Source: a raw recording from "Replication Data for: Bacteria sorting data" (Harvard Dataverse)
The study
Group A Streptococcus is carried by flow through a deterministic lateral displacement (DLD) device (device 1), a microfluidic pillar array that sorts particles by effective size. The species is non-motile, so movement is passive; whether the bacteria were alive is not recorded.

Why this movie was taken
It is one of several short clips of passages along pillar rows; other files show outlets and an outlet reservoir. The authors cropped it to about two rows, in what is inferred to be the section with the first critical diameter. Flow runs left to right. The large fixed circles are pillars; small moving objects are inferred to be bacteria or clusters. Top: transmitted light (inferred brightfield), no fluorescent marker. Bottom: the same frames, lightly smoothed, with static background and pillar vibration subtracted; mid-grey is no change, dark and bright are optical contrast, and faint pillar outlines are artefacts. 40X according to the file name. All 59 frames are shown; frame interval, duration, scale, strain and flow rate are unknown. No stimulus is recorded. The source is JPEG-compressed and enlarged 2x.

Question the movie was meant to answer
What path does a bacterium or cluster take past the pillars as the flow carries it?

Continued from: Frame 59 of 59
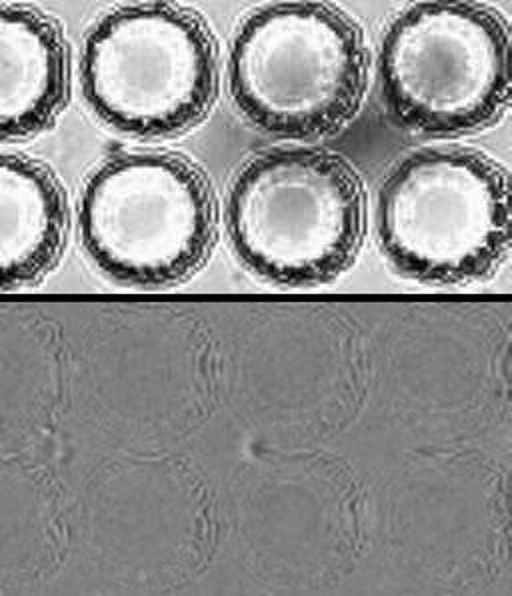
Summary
Group A Streptococcus does not swim, so laminar flow carries its pairs, chains and clumps. The pillar array should sort them by effective size: small ones follow their streams and zigzag, while large ones are bumped along a row. Times are frame numbers because the interval is unknown. A lobed clump leaves the first gap (1–7) and passes the second (about 12–21), third (31–37) and fourth (45–54), then leaves view by 59. It slows in each wide space and roughly doubles its pace in each gap, as continuity predicts. It crosses three side openings nearly straight, changing outline without visibly shedding cells. A smaller particle ahead moves more slowly, meets or overlaps the clump around 26, and is probably the faint speck that drops behind it from about 41. A newcomer, probably a pair or short chain, enters around 30, crosses two openings and reaches the third pillar by 59. A fainter bright particle follows from about 50. Meanwhile still fainter particles change lanes through the openings between the upper pillars.

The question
The movie answers this in large part. The clump runs almost straight between the two pillar rows, near mid-gap, and passes over each successive lower pillar rather than dropping below it (3–12, 17–31, 35–45 and 50–59). The newcomer takes the same lane past two openings (30–59), and the smaller particle probably does too, though its identity is lost in places. Other faint, small particles take the other path. One is sinking through the third upper opening from frame 1 and bends into the clump's lane by about 14–17. One enters the first upper opening from about 12 and is halfway across by 59. A third passes two openings and then turns into the third (about 50–59). This contrast is what bumping of a large clump and zigzagging of small particles would give, and the clump's outline does fill most of the apparent gap. It is not proof: pillar contact cannot be seen, row offset and scale are unknown, a zigzagging particle also runs straight between switches, and some small particles stayed in lane. Sorting by shape is not tested, although sorting of a related species, Streptococcus pneumoniae, by chain length has been reported [PMC7770818].

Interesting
First, the clump holds together through four gaps while its outline changes. Its cocci may share uncleaved walls or be bound by surface proteins; in Group A Streptococcus, loss of SpyB produces large aggregates, most likely through defective cell separation [PMC5061733]. I am fairly sure of the cohesion, but not of its cause. Septum staining, protease treatment and faster flow could test it. The clump's switch from dark to bright and back is not good evidence of a depth change, because a different cluster in another clip does the same over the same pillars.

Second, the clump overtakes the small particle around 26–41, and the speck that then trails it has the same relative pace and lane position. The encounter therefore probably produced no lasting adhesion. Confidence is moderate, because the particle is hidden in between and depth is unknown. Two-colour labelled cells and confocal tracking would show whether they touched.

Third, dark material stays on the second lower pillar's upstream shoulder throughout, and is there in another clip too; passing particles neither visibly stick nor dislodge it. It could be adherent bacteria or debris, and would locally narrow the gap. Persistence is certain; bacterial identity is a guess. DNA or wall staining, longer recording and passivated pillars could test it.

